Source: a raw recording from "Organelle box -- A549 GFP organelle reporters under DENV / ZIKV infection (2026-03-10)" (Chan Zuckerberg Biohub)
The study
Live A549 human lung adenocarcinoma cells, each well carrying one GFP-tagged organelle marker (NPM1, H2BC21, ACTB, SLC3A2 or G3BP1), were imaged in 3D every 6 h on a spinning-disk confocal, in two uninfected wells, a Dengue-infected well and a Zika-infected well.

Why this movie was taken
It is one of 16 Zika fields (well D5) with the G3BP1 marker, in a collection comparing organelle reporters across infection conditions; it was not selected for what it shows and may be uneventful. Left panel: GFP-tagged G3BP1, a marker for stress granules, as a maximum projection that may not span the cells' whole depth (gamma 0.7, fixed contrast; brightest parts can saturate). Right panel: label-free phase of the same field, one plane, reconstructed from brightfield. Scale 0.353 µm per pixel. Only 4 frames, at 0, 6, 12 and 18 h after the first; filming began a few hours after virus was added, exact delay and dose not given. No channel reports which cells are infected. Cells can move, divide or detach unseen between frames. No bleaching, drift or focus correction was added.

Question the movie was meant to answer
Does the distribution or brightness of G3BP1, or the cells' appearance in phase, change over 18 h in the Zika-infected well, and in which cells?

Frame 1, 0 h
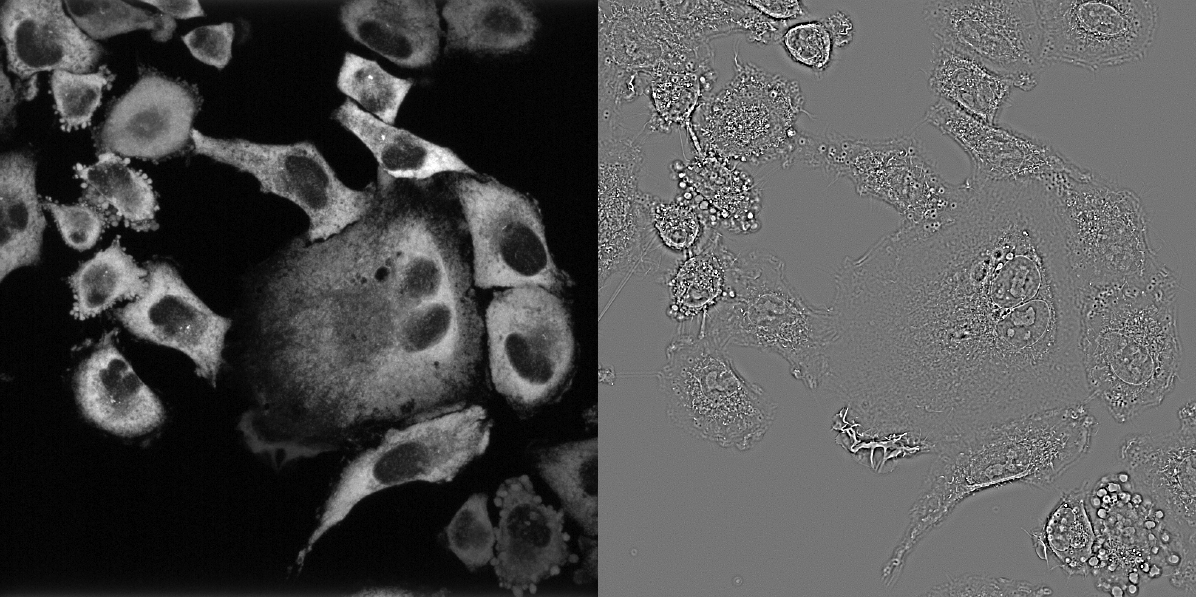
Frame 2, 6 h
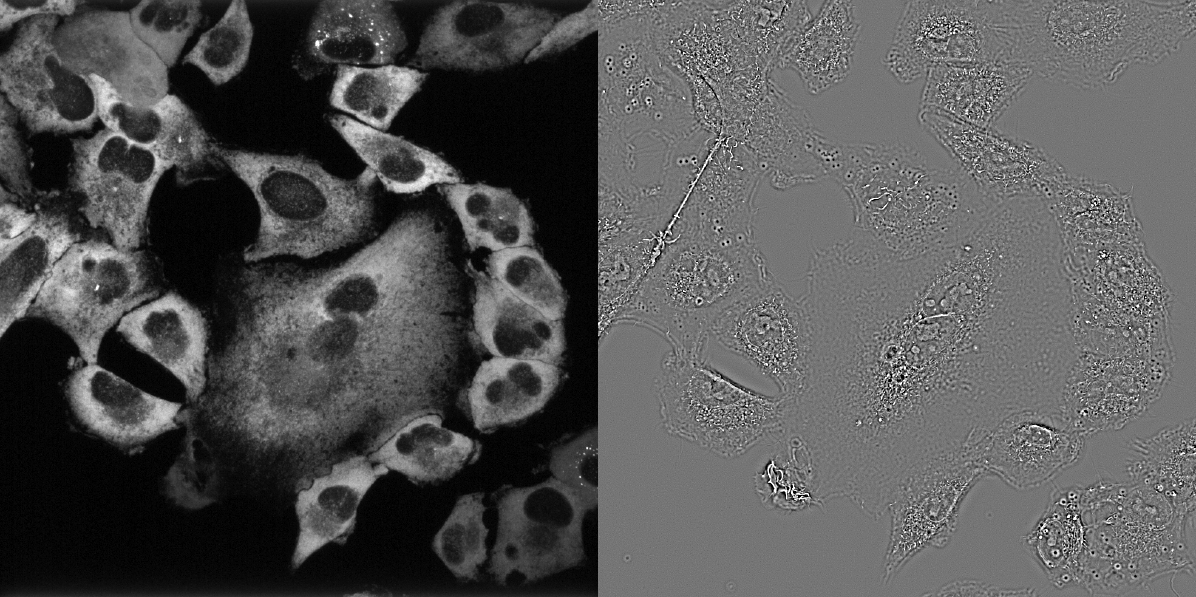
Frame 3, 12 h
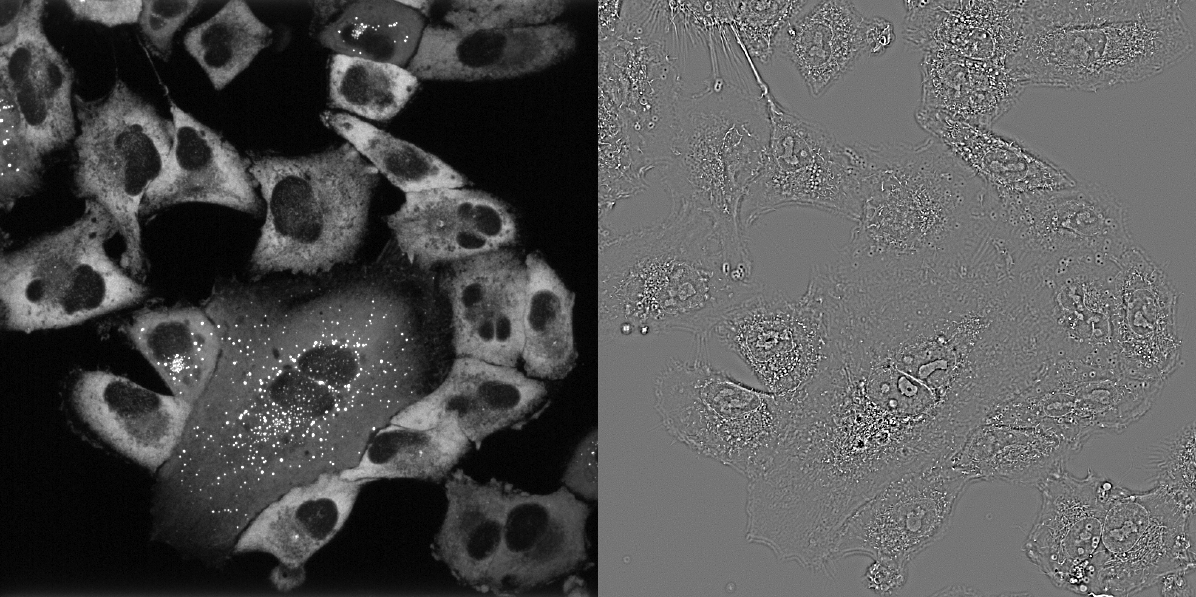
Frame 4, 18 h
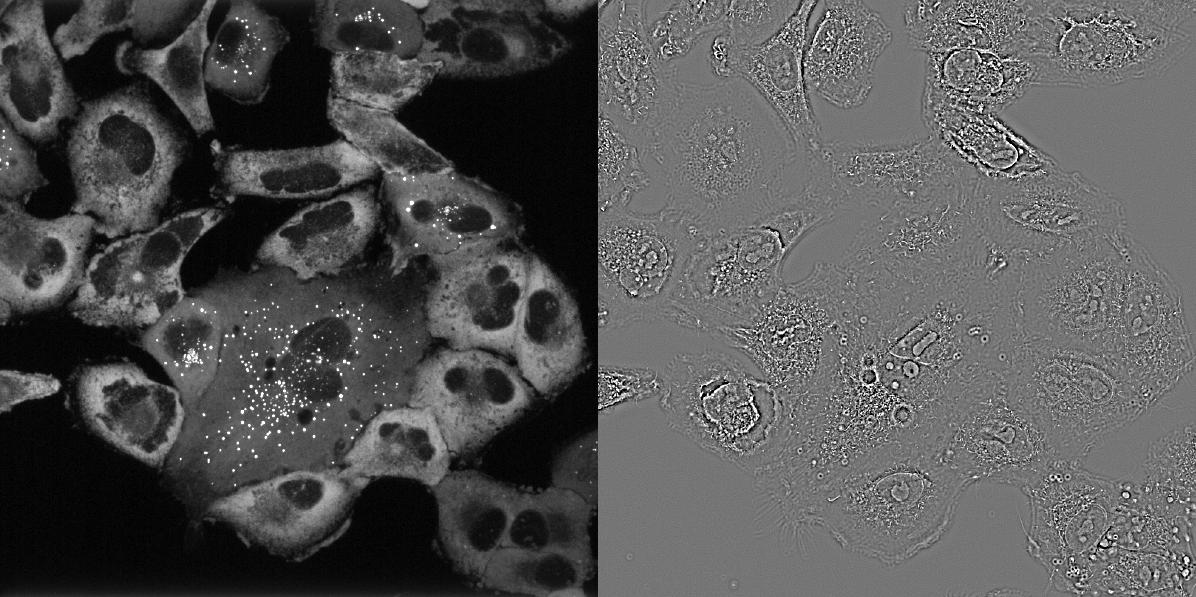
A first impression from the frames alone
Condensation goes with loss of the fine mottled texture in the remaining cytoplasmic G3BP1. Seen: at 0 and 6 h the giant cell's cytoplasm is grainy, with fine G3BP1-poor mottling. At 12 and 18 h the pool between puncta is almost featureless. The triangular cell changes in the same way, and so does the upper flank cell between 12 and 18 h. Neighbours without puncta stay mottled. Dimming alone is a weak explanation, because the giant cell's overall level hardly changed and it was grainy when equally dim. Inference: the cytoplasm may change state along with condensation. Loss of mRNA- or polysome-bound G3BP1 (as RNase L decay would cause), collapse or redistribution of ER and mitochondria, or cell thickening could each do this. If it precedes puncta, it could be an early label-free or texture readout of the response.

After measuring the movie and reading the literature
Cytoplasmic G3BP1 smooths out when granules appear
In 8 of 10 followed cells in one Zika-infected well, as G3BP1 gathered into bright dots the G3BP1 left in the cytoplasm lost at least half of its fine mottling within one 6 h step, which none of 12 steps without dots did; the cause is untested and a thicker projection is not excluded.

What cannot be tested comes first: these movies hold no single z-planes, RNA stain, organelle dye or infection marker, so the cause of the effect is open.

G3BP1 normally fills the cytoplasm with a fine mottling, and condenses into dots when a cell senses double-stranded RNA or stops translating. The first reader noticed that the G3BP1 left between dots looks featureless. This is real in most cells. With gamma undone and dots masked, correlated sub-micrometre texture fell by half or more in 8 of 10 followed Zika-well cells in the first frame with dots, as in the giant cell (21.5 to 3.3). One cell fell partly, and the triangular neighbour first rose. None of 12 steps without dots halved. Matched for brightness, dot-bearing regions were about five-fold smoother than dot-free ones, except among the brightest tiles. Pooled values agree in three other fields of the well, weakly in one at 18 h, and in one Dengue field; one uninfected field shows neither dots nor smoothing. That is one well per virus. At least one dot-bearing cell stayed grainy, so 'every puncta-bearing cell' is too wide.

Could processing produce it? Masking explains a small part: transplanted masks lower the texture from 22.6 to 16.8, and unmasked tiles beside dots still read 6.5. Blur does not. Maximum projection could: three to five independent layers simulate the drop, and rounded mitotic cells are as smooth. Against this, cell outlines barely change and the pool dims. Cell height is unknown, so thickening stays a serious rival. Haze from dots could match numerically, but the pool is equally smooth 4-7 µm from bright dots.

Phase texture at the same spots does not fall consistently, arguing against gross organelle clearance; phase cannot see the ER, so rearrangement there is open.

The proposed early readout came out against: in five cells sampled twice beforehand, texture did not halve before dots. A lead shorter than 6 h cannot be tested.

The likeliest cause, inferred, is loss of RNA-bound G3BP1. In A549 cells RNase L strips cytoplasmic mRNA, makes small G3BP1 bodies and shifts G3BP1 towards the nucleus (PMC9651596, PMC7008361). The nuclear shift here was mixed, and the texture holds dark voids as much as grains. Polysome collapse is known to fluidise cytoplasm (PMC10312499). What remains new is the smoothing of the residual pool, not described in the passages I read or in the record.

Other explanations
1. Thickening with maximum projection (about 22%). For: simulated maximum of 3-5 independent mottled layers gives cov2 6.0-3.5 and SD 0.110-0.101, close to puncta tiles (4.8, 0.094). Puncta-free mitotic cells are as smooth (2.8-15.5). Against: it needs about four-fold more independent layers, yet hand outlines barely change (main giant 7069 to 6409 µm², ZIKV12 top 1733 to 1592, ZIKV3 binucleate 2097 to 2554, ZIKV12 bottom 1037 to 1228), and pool brightness falls. Height was not measured; single planes needed.
2. ER/mitochondrial collapse or virus-induced ER rearrangement (about 20%). For: voids are half the texture. Against: phase texture does not fall; but phase is one plane and does not resolve ER.
3. Haze from puncta (about 4%). For: added haze equal to the pool would give cov2 5.7. Against: the pool dims (0.243 to 0.205) and smoothing does not depend on distance.
4. Defocus, bleaching or noise (<3%). Against: sharp puncta, mottled neighbours in the same frame; Gaussian blur of 1 px does not lower cov2 (24.3), 1.5 px only to 15.1.
5. Puncta masking: contributes (22.6 to 16.8) but insufficient.
6. Smoothing precedes puncta: came out against. In five cells with two earlier frames there was no halving before puncta (18.5 to 21.5; 34 to 36; 29 to 34; 18 to 15; 31 to 28). A lead under 6 h is untestable.

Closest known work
Nearest: PMC9651596 (opened, passages read): RNase L strips cytoplasmic mRNA in A549, gives G3BP1 RNase L bodies and shifts G3BP1 towards the nucleus; dengue also studied. Same cell line and likely pathway. Left as new: the residual cytoplasmic pool losing sub-micrometre texture in living cells.
PMC7008361 (opened, passages read): small spherical G3BP1 bodies in A549 after poly(I:C); the words diffuse, texture, smooth, homogen have no match in its text.
PMC10312499 (opened, passages read): polysome collapse and mRNA condensation fluidise cytoplasm, G3BP1/2-dependent in U2OS; measured by particle diffusion after drugs, no virus, no residual G3BP1 texture.
PMC11234502 (opened, passages read): review; RNase L bodies in Dengue, Zika, West Nile infection. Explains puncta, not smoothing.
PMC6613768 (opened, passages read): Zika relocalises G3BP1 to dsRNA sites in Huh7; no texture result in those passages.
PMC8177694 (opened, passages read): RNase L response in dengue-infected A549, varies by cell.
Figures of these papers could not be viewed; a smooth pool might be visible there without being described.

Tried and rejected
First texture map discarded: puncta leaked into the background estimate. Hand-placed discs discarded: many crossed cell edges. Skewness uninformative. Nuclear ratio mixed, and one value (ZIKV3 dim group f4) came from a misplaced nucleus. Automatic nuclear areas too fragmentary to use for thickness; replaced by hand outlines. Simulations of masking, projection, haze and blur run: masking and blur insufficient, projection and haze able in principle. Literature search for texture of diffuse G3BP1 found nothing relevant.

